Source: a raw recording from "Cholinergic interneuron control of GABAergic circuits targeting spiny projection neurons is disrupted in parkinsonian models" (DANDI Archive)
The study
The authors ask how striatal cholinergic interneurons, which release acetylcholine, act on GABAergic interneurons that regulate spiny projection neurons, comparing healthy mice with Parkinson's disease models in brain slices.

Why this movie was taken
The collection measures electrically evoked acetylcholine release in control and model mice, with repeated trials per field. This is a model mouse (C57BL/6 male; keywords list dopamine depletion), mouse 2, slice 1, field 5, trial 3; the session label suggests no drug. A live 280 µm sagittal slice of striatum was imaged by two-photon at 920 nm. GRAB-ACh3.0 is a membrane sensor that brightens on binding extracellular acetylcholine. Left: fluorescence, fixed contrast. Right: dF/F against the 3 s before the pulse, -20% (black) to +150% (white). The scanned disc is 50 µm across (0.13 µm pixels); corners and central dot are unscanned. 228 frames, 0 to 11.66 s, about 51 ms apart. One electrical pulse is logged at 4.95 s, from a bipolar electrode outside the field. Three-frame temporal smoothing blurs onset slightly; spatial smoothing, stronger on the right, limits fine detail. Flicker is photon noise; motion and bleaching are uncorrected. No structures are labelled.

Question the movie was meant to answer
Does the sensor signal change after a single pulse in this field, and if so when, where, by how much and for how long?

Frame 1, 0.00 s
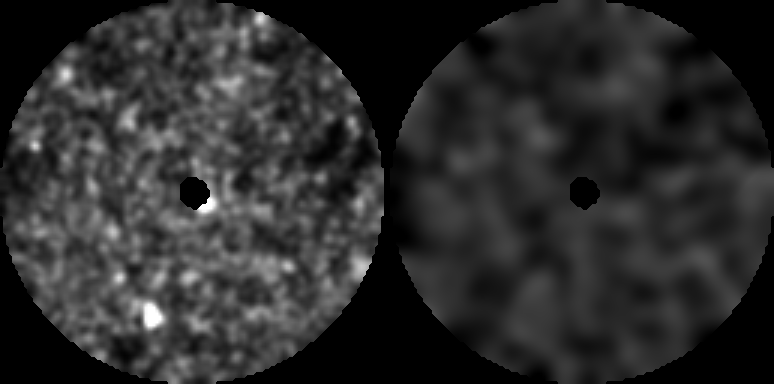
Striatal neuropil is at rest here, nearly five seconds before the pulse, with no release event to be seen. The tissue is a dense mesh of axons, dendrites and glial processes. Cholinergic interneurons are only a small fraction of striatal neurons, but their beaded axons branch so heavily that release sites lie within micrometres of almost any point (PMC8878708). They fire on their own even without synaptic input (PMC6587740), and acetylcholinesterase and diffusion clear each release quickly, so a low ambient tone is likely.

GRAB-ACh3.0 sits in cell membranes and reports transmitter reaching their outer face. Its finely mottled signal fits many thin processes packed below clear resolution; darker patches may be cell bodies or poorly labelled tissue, and the few compact bright spots could be sensor aggregates or autofluorescence. The sensor is about 6% brighter than in the reference seconds, spread over the whole field, which fits fluorophore not yet bleached better than raised acetylcholine. Absolute tone cannot be read from a relative signal.

The pulse should depolarize cholinergic axons directly and may also recruit other fibres that influence them. In this model mouse, probably dopamine-depleted, weaker D2 and M4-autoreceptor restraint (PMC6587740) could alter release, but one trial without a control cannot test that.

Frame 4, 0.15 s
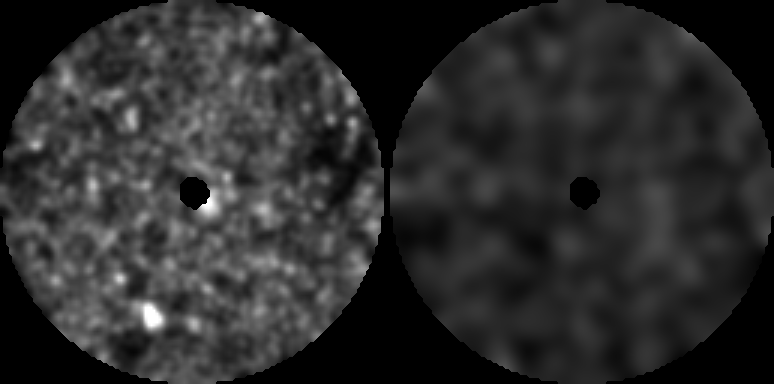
The striatal neuropil stays at rest, with no detectable release over these 150 ms. The whole field remains about 6% brighter than in the reference seconds, an even offset that fits early bleaching rather than high acetylcholine tone. On top of it, faint patches in the dF/F map fade and reappear elsewhere from frame to frame. In similar slice recordings GRAB-ACh3.0 fades with a time constant of roughly a quarter to a third of a second, so a real release event large enough to see should hold its place across these frames. The shifting patches therefore look like photon noise rather than brief release from single axon varicosities.

Spontaneous firing of cholinergic interneurons is not excluded: small or steady release could hide in the noise or be absorbed into the baseline. The compact bright spots and the darker area near the field's edge persist, so they are real features of the tissue or its labelling, and the slice is holding still enough to compare the same neuropil before and after the pulse.

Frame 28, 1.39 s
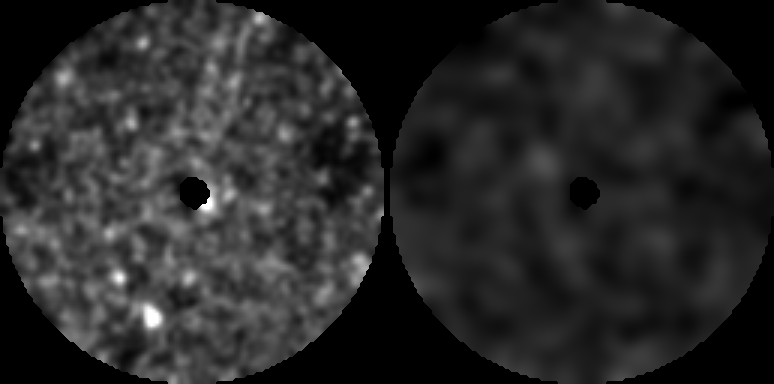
The neuropil remains at rest with no confirmed release event, while the sensor as a whole dims: its field-wide excess falls from about 6% to 2% by 1.39 s. The loss is fast at first and then slows, and shared by the field, as expected of bleaching when scanning begins. A fall in acetylcholine tone could look the same and is not excluded.

The strongest local candidate is a small patch beside the centre at about 1.18 s, reaching roughly +30%. It builds and vanishes within about 0.2 s and falls to near its surroundings in three frames. GRAB-ACh3.0 loaded by a real burst should rise abruptly and then fade over several tenths of a second, so photon noise is more likely than release from one varicosity. A second patch near the centre at 1.39 s is of similar size and can only be judged by whether it lasts.

Two faint parallel lines near the field's edge at 1.39 s could be membrane label outlining a dendrite or fibre, but they need to recur before being trusted.

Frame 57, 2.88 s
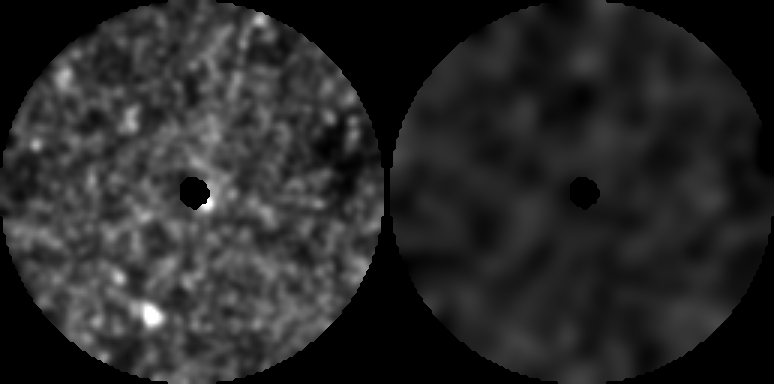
The neuropil is still at rest, with no sustained change in extracellular acetylcholine across these 1.5 s. A soft patch of sensor signal near the centre at 1.39 s is gone by 1.64 s, and later patches appear in new places, again too brief for the slow dimming expected of GRAB-ACh3.0. From about 1.95 s the frames form part of the dF/F reference, so their near-zero average is partly built in. The more useful evidence is that no region stays raised or lowered from one sampled frame to the next. Any tonic release by cholinergic interneurons is therefore steady, or too small to separate from noise.

The paired faint lines near the field's edge partly recur at 2.88 s along the same course, which strengthens the case for a labelled process, perhaps a dendrite outlined by its membrane. A rounded dim patch a few micrometres wide also recurs nearby, and could be the edge of a cell body, a fibre bundle or a capillary.

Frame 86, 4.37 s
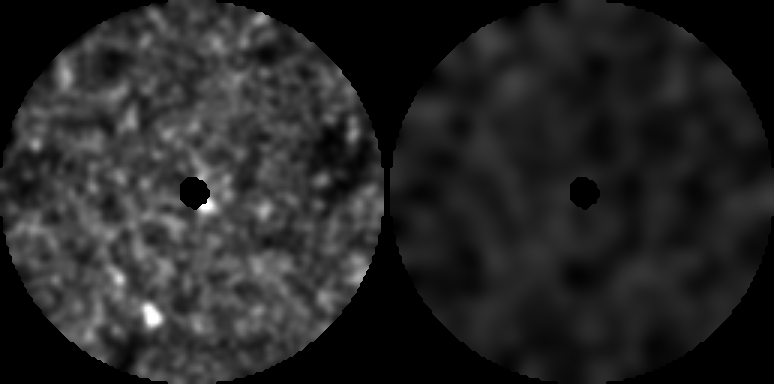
The neuropil stays at rest up to about 0.6 s before the pulse, with no sustained rise or fall in extracellular acetylcholine. The field-wide sensor signal drifts down by only about 1-2% across these seconds, in keeping with slow bleaching. Weak patches differ at each sampled moment, and none persists as a bound sensor population should. All of these frames lie within the dF/F reference, so their near-zero average is partly built in; what they add is that no coordinated release swept the field. Cholinergic interneurons may still be firing, with cholinesterase keeping each release too small or brief to see in one trial.

The compact bright spots and the dark area near the edge hold position, so drift should not mimic a response. The thin strand near the edge is faint at 4.37 s but stands out when the preceding seconds are averaged, so a labelled fibre or dendrite really is there. The rounded dim profile near the edge persists in the same way, about 6 µm across with a brighter rim, which suits a small soma lacking sensor inside. Evoked release should stand out as a rise that outlasts several frames, unlike this flicker.

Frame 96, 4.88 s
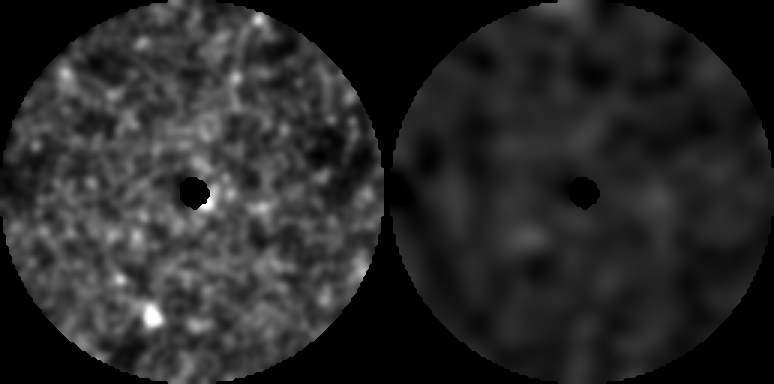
The first trace of the evoked response is probably already present in the frame labelled 4.88 s, although the tissue itself is still unstimulated. The field-wide sensor signal lifts by 3-4% above the preceding frames, a small change but several times the usual frame-to-frame variation. It is concentrated around the centre, where it reaches about +5-10%, and absent toward the rim.

This should not be read as anticipatory release. Three-frame smoothing mixes in a quarter of the next scan, and that scan spans the pulse. The central bias probably arises because the centre is scanned later in each frame than the rim, so only the centre of that next scan had time to respond.

Otherwise the neuropil is at rest. The compact bright spots and the dark area near the edge hold position, so the slice enters stimulation stable, with evoked release to be measured from a flat baseline whose absolute acetylcholine tone remains unknown.

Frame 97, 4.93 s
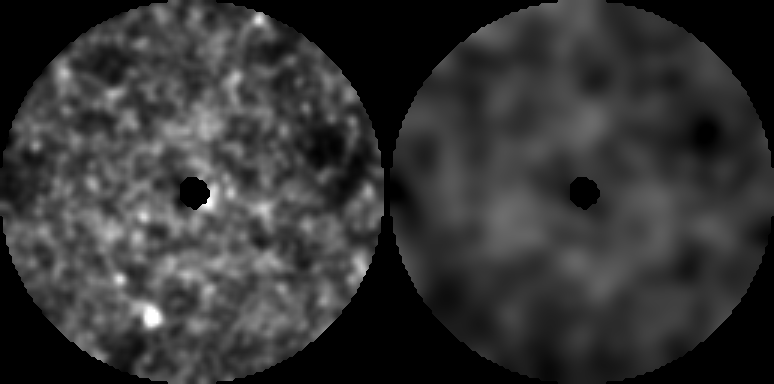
Acetylcholine is starting to rise through this patch of neuropil as the pulse arrives. GRAB-ACh3.0 lifts to about +17% on average in one frame, graded from roughly +30% in the neuropil around the centre to under +10% near the rim. Earlier flicker brightened some spots while others dimmed; a rise shared by the whole field is different.

The label falls about 20 ms before the logged pulse, but this frame's scan spans it and smoothing borrows from the next, so this is not release ahead of stimulation. The centre-to-rim gradient is also unlikely to be a wave of release. It recurs in other fields of this study, control and model alike, as expected if each scan reaches the centre last, after the pulse has fired.

The pulse probably fires many cholinergic axons together, and calcium entry triggers vesicle release within milliseconds. An axonal spike would cross 50 µm in well under a frame, so near-simultaneous onset is expected. A dim spot in the poorly labelled area shows no rise, perhaps because little sensor membrane lies there.

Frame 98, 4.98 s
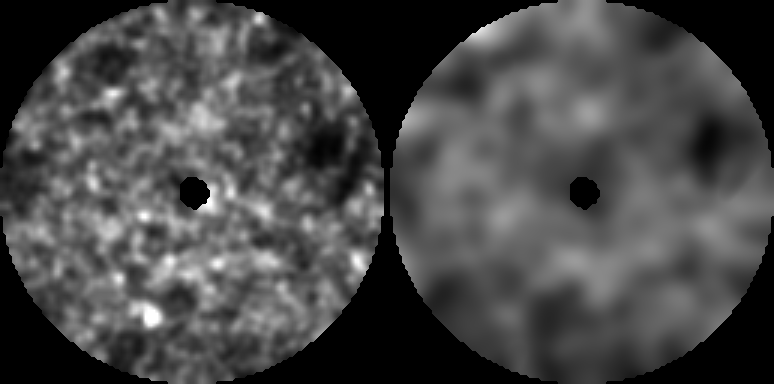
Acetylcholine release is now evident across this patch of neuropil: GRAB-ACh3.0 has more than doubled its rise, from about +17% to +40% on average, with patches near +80-90%. The outer neuropil has now risen too, so the lead of the centre in the previous frame was probably scan timing. With that allowed for, no front spreads across the field, as expected if many cholinergic varicosities release nearly together and transmitter only has to diffuse micrometres to sensor.

Release itself is probably over within milliseconds and cholinesterase is already clearing it. The apparent ramp owes much to temporal smoothing, so it does not show that release is still going on; sensor activation may add some delay.

Patches above and beside the centre recur, hinting at denser release sites or sensor, though neighbouring frames share smoothed data. The poorly labelled area still holds a spot near or below baseline, consistent with a soma or vessel lacking responsive membrane, but ratios there are noisy.

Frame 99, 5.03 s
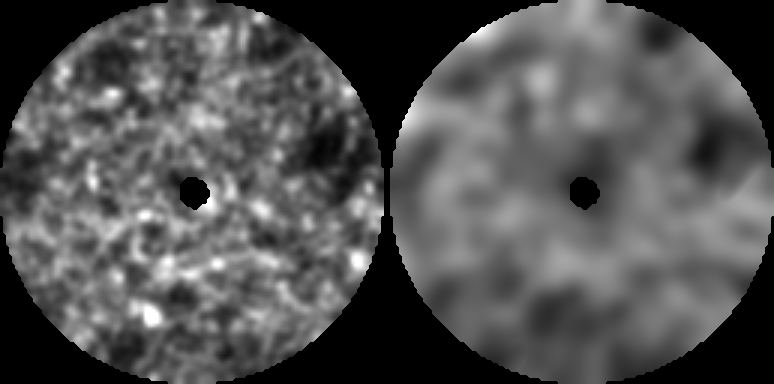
Acetylcholine bound to the sensor is at or near its peak across the neuropil. GRAB-ACh3.0 reaches about +52% on average, up from +40% in the previous frame. This is the first frame whose smoothing window falls wholly after the pulse-spanning scan, so most of the ramp since 4.93 s was a fast rise spread over three frames. A smaller true climb remains, which fits binding and sensor activation over several tens of milliseconds.

Patches above the centre and to one side of it persist, and one nearby strengthens to about +100%, roughly twice the field average. They could be clusters of cholinergic varicosities or membrane with more responsive sensor. Other high values lie at the field's rim, where they are less reliable. The poorly labelled area hardly responds, and a patch beside the centre stays near +15%. That patch sits on one of the compact bright spots, so it may be unresponsive fluorescence diluting the fractional rise rather than neuropil receiving less acetylcholine. The response is thus broad but uneven, with no wave crossing the field.

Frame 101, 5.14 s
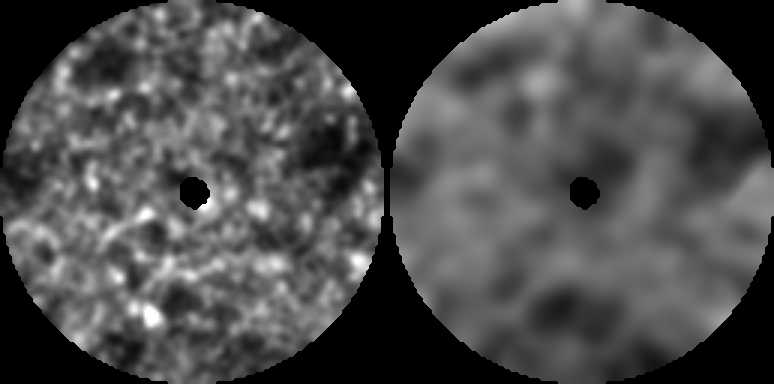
Net sensor activation has passed its peak, and the neuropil is starting to recover as acetylcholine is cleared. GRAB-ACh3.0 holds near its maximum until about 5.09 s, then eases from roughly +50% to +44% on average by 5.14 s. The peak thus falls within about 0.15 s of the pulse, as expected for one brief release. The early fall is gentle: some 83% of the peak remains here, whereas five other fields of the study keep only about 64-78% at the same moment. The sensor can evidently dim faster than this, so unbinding alone may not set the pace; slower local clearance or slightly prolonged release could contribute.

The fall is broad, with no retreating front. One patch above the centre sinks to the field average, while another to its side stays raised though weaker. Low responses persist in the poorly labelled area, beside the centre and in a patch farther out. That last patch lies around the brightest compact spot, which would fit autofluorescence or unresponsive sensor aggregate diluting the fractional rise, although a neighbouring dark, perhaps cellular, profile could contribute.

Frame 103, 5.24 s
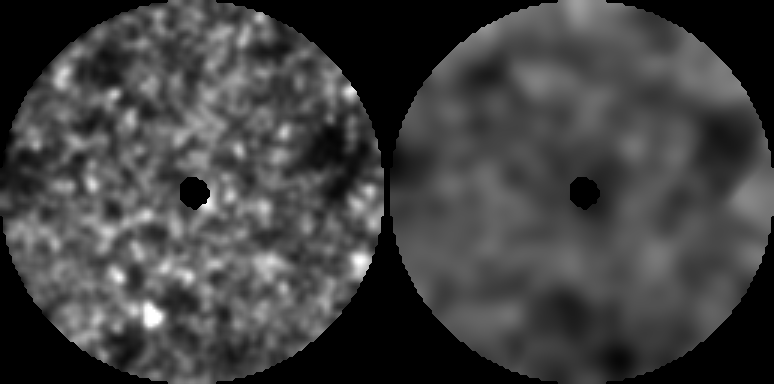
The neuropil is now clearly recovering: sensor-bound acetylcholine keeps falling, which confirms that net activation has passed its peak. GRAB-ACh3.0 drops in two successive steps, from about +44% at 5.14 s to +31% on average. The decline is field-wide, with no retreating front, as expected if cholinesterase and diffusion over micrometres end the signal locally rather than transmitter draining away to one side.

About 40% of the peak is lost within roughly 0.15-0.2 s. The rate reflects clearance and sensor unbinding together. In other striatal slices, an inhibitor of acetylcholinesterase lengthens the decay of the GRAB-ACh3.0 signal after a single pulse (PMC13449880), so clearance does help set such a fall, although this trial cannot separate the two.

The patch above the centre, to one side, persists but weakens. The low patch near the brightest compact spot changes little while its surroundings fall, so it probably marks poorly responsive material rather than faster clearance.

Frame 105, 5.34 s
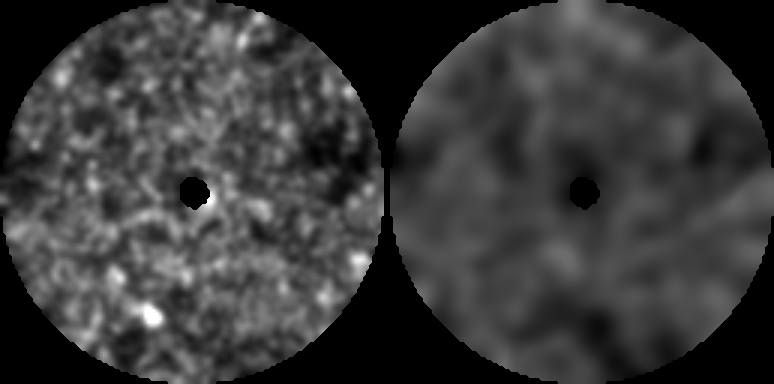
The neuropil keeps recovering as acetylcholine is cleared and GRAB-ACh3.0 unbinds. The sensor signal falls from about +31% to +23% on average, having passed half of its peak near 5.30 s, about 0.35 s after the pulse. The steps are getting smaller, as expected when a bound pool empties without fresh release; a second wave from recruited circuits or rebound firing of cholinergic interneurons is not evident. Five other fields of this study halve sooner, by about 5.19-5.24 s, so the sensor is unlikely to be the only brake here; free acetylcholine may have lingered a little, though differences in slice condition could also contribute.

The unevenness shrinks in proportion to the response rather than reshuffling: patches that were strong at the peak are still the stronger ones, and the poorly labelled area remains lowest. One small patch at the rim fades more slowly than the rest, but rim values are too noisy to call this locally slow clearance.

The low patch around the brightest compact spot is still nearly flat, within a few percent of zero, which supports unresponsive fluorescence there.

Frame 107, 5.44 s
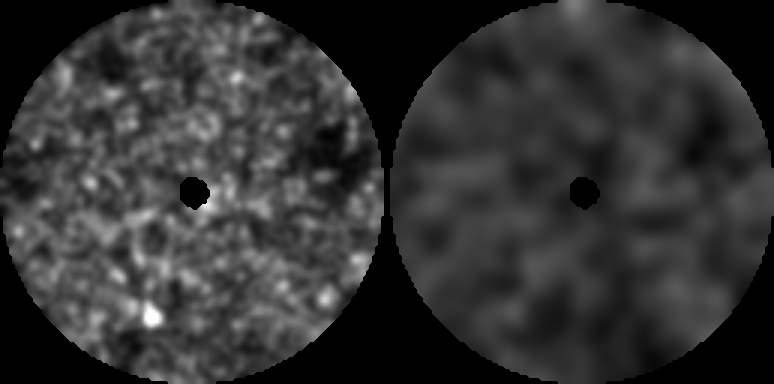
The neuropil is still recovering, as cholinesterase clears acetylcholine and GRAB-ACh3.0 lets go of what it had bound. The sensor signal slips from about +23% to +14% on average, so some 70% of the peak is gone within half a second of the pulse. The fall follows a roughly exponential course with a time constant near 0.3 s. That pace combines sensor unbinding with whatever transmitter still lingers, and weak continuing release cannot be excluded.

No secondary rise interrupts the fall, so a rebound burst from cholinergic interneurons is not evident. The poorly labelled area stays near or below baseline. Elsewhere individual soft patches are now close to the noise, yet the map as a whole still resembles that at the peak, with stronger and weaker places largely preserved. The unevenness is therefore a lasting property of this tissue, such as the density of release sites or of responsive sensor, rather than chance flicker, although it cannot be tied to single varicosities.

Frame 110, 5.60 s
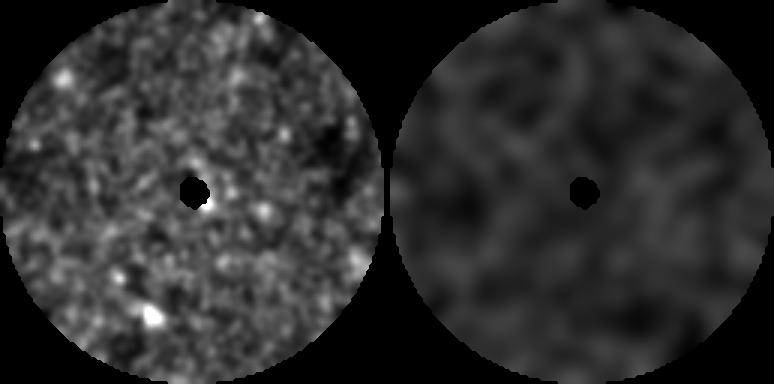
The neuropil is nearly back to rest, with most of the acetylcholine that had bound the sensor now released and cleared. GRAB-ACh3.0 eases from about +14% to +8% on average, leaving roughly a sixth of the peak some 0.65 s after the pulse. Losing about two fifths of what remained in 0.15 s matches the earlier pace, so a single decay with a time constant near 0.3 s describes the recovery so far. A slow tail, which might suggest lingering transmitter or continued release, is not evident, though a weak one could hide at this level.

A dim spot to one side of the centre deepens to near or below baseline, and thin raised strands appear around other dim spots. These shapes are no larger than the resting flicker and share smoothed data, and the map no longer resembles that at the peak, so they are not evidence of local clearance or labelled processes. The poorly labelled area now stands out less because its surroundings have fallen toward it.

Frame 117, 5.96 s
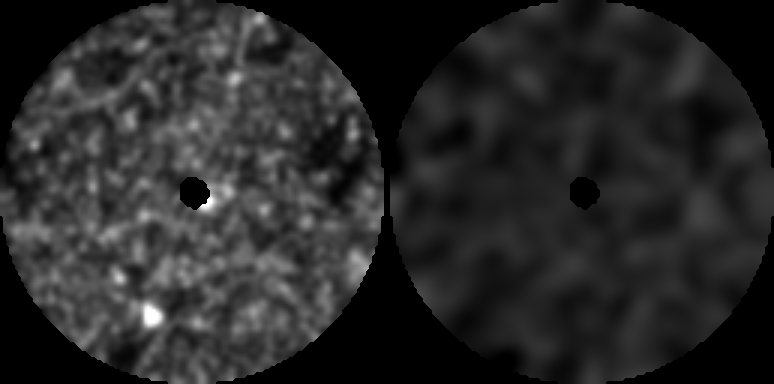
The neuropil has essentially returned to rest, with sensor-bound acetylcholine just above its pre-pulse level about 1 s after stimulation. GRAB-ACh3.0 slips from about +8% at 5.60 s to +2% on average, continuing the earlier decay without a plateau. Clearance has therefore probably ended the single release almost completely. No dip below baseline or later rise spans the field, so neither a pause nor a rebound in cholinergic interneuron firing is evident, though either could be small or masked by sensor unbinding.

A rounded dark profile near the field's edge, a few micrometres across, looks sharper at 5.96 s, with a thin curved strand beside it. The profile is a lasting feature of the tissue, probably a soma or large dendrite with sensor only in its membrane, and its clarity in one frame varies with photon noise. The tissue pattern otherwise matches the resting field as well as in later frames, so the slice has neither shifted nor remodelled.

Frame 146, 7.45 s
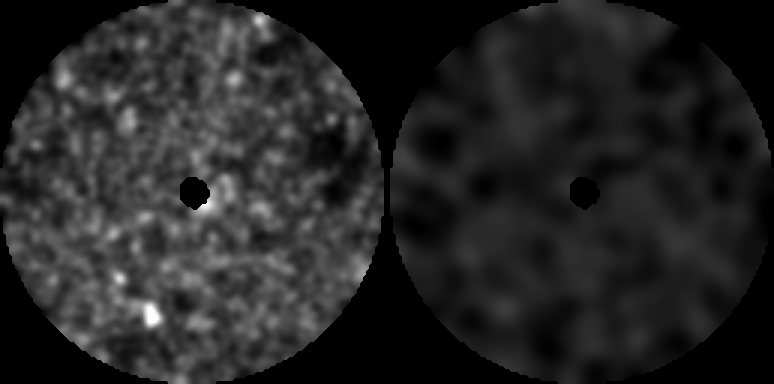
The neuropil has settled back to rest and stays there from about 1 to 2.5 s after the pulse, so the single release of acetylcholine left no sustained change that this trial can resolve. GRAB-ACh3.0 averages about 1% below the reference level, which is where it already stood in the last half second before the pulse. No dip is therefore left to explain by a pause in cholinergic interneuron firing, although a very small one could be hidden by bleaching. No shared later rise appears, so delayed or rebound release is not evident.

Dim spots still come and go. The deepest often fall in the poorly labelled area, where little sensor makes the ratio noisy, so they need not mean local loss of transmitter. The compact bright spots and the dark profiles keep their places, so the same neuropil is being compared before and after the response.

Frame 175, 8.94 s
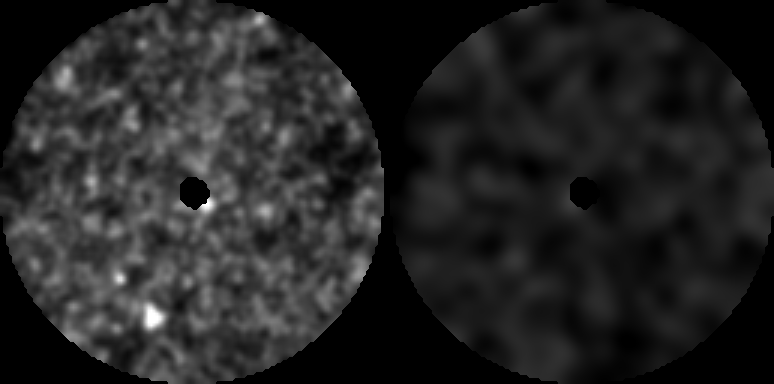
The neuropil stays at rest from about 2.5 to 4 s after the pulse, with no late change in extracellular acetylcholine. GRAB-ACh3.0 drifts from about 1% to 3% below its reference level across the whole field. The drift follows the slow decline already present before the pulse, so bleaching accounts for it without a fall in cholinergic tone. No delayed second release stands out, though a change of a percent or so in either direction could be hidden.

A weak patch of sensor signal near the field's edge appears in roughly the same place at 8.68 and 8.94 s. Spontaneous release there is possible, but the patch is no stronger than the resting flicker and changes shape, so noise remains likelier. Other raised and dim spots do not persist.

The compact bright spots and the poorly labelled area keep their positions, so gross drift is unlikely to be hiding a response. Cholinergic interneurons may still be firing, with cholinesterase keeping their output too steady or small to resolve in this trial.

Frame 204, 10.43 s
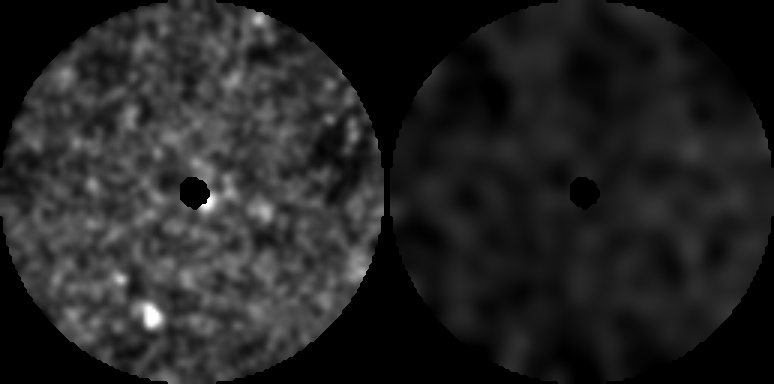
The neuropil remains at rest from about 4 to 5.5 s after the pulse, with no late release or lasting shift in acetylcholine tone that this trial can resolve. GRAB-ACh3.0 levels off about 4% below its reference level, as slow bleaching predicts, and other fields of this study end similarly low. The weak edge patch noted at 8.94 s does not hold its place in later frames, so it was probably noise rather than spontaneous release.

A flat sensor signal shows that transmitter has been cleared, but not that the cholinergic terminals have fully recovered. In other work, M2 and M4 muscarinic autoreceptors inhibit the presynaptic calcium channels that trigger acetylcholine release, and dopamine depletion weakens the M4 effect (PMC6587740). Any such after-effect of this release would be invisible here without a second pulse. The compact bright spots and poorly labelled area hold position, so gross drift is unlikely to be masking a slow change.

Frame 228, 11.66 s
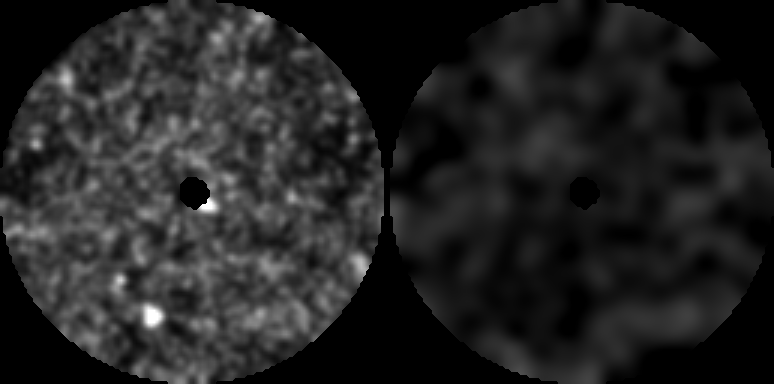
The neuropil ends the trial at rest, with no late acetylcholine release from 5.5 to 6.7 s after the pulse. GRAB-ACh3.0 stays about 3-4% below its reference level, as bleaching predicts. Patches look somewhat stronger at 11.66 s, but raised and dim spots appear together and the field average does not rise. This last frame has no following frame to smooth with, so extra noise is likelier than spontaneous release.

Over the whole trial, one pulse evoked one broad, brief acetylcholine signal: nearly synchronous across the field, peaking at about +52% within 0.1-0.15 s, halving by about 0.35 s and essentially gone by 1 s. That course fits near-simultaneous release from many cholinergic varicosities, then clearance by cholinesterase and diffusion, seen through the sensor's own unbinding. Stronger and weaker places kept their pattern from the peak until about 0.5 s after the pulse, so the response was truly uneven, though release density cannot be separated from sensor responsiveness. A rebound was not seen. Whether dopamine loss altered release size or clearance needs matched control slices and repeated trials.

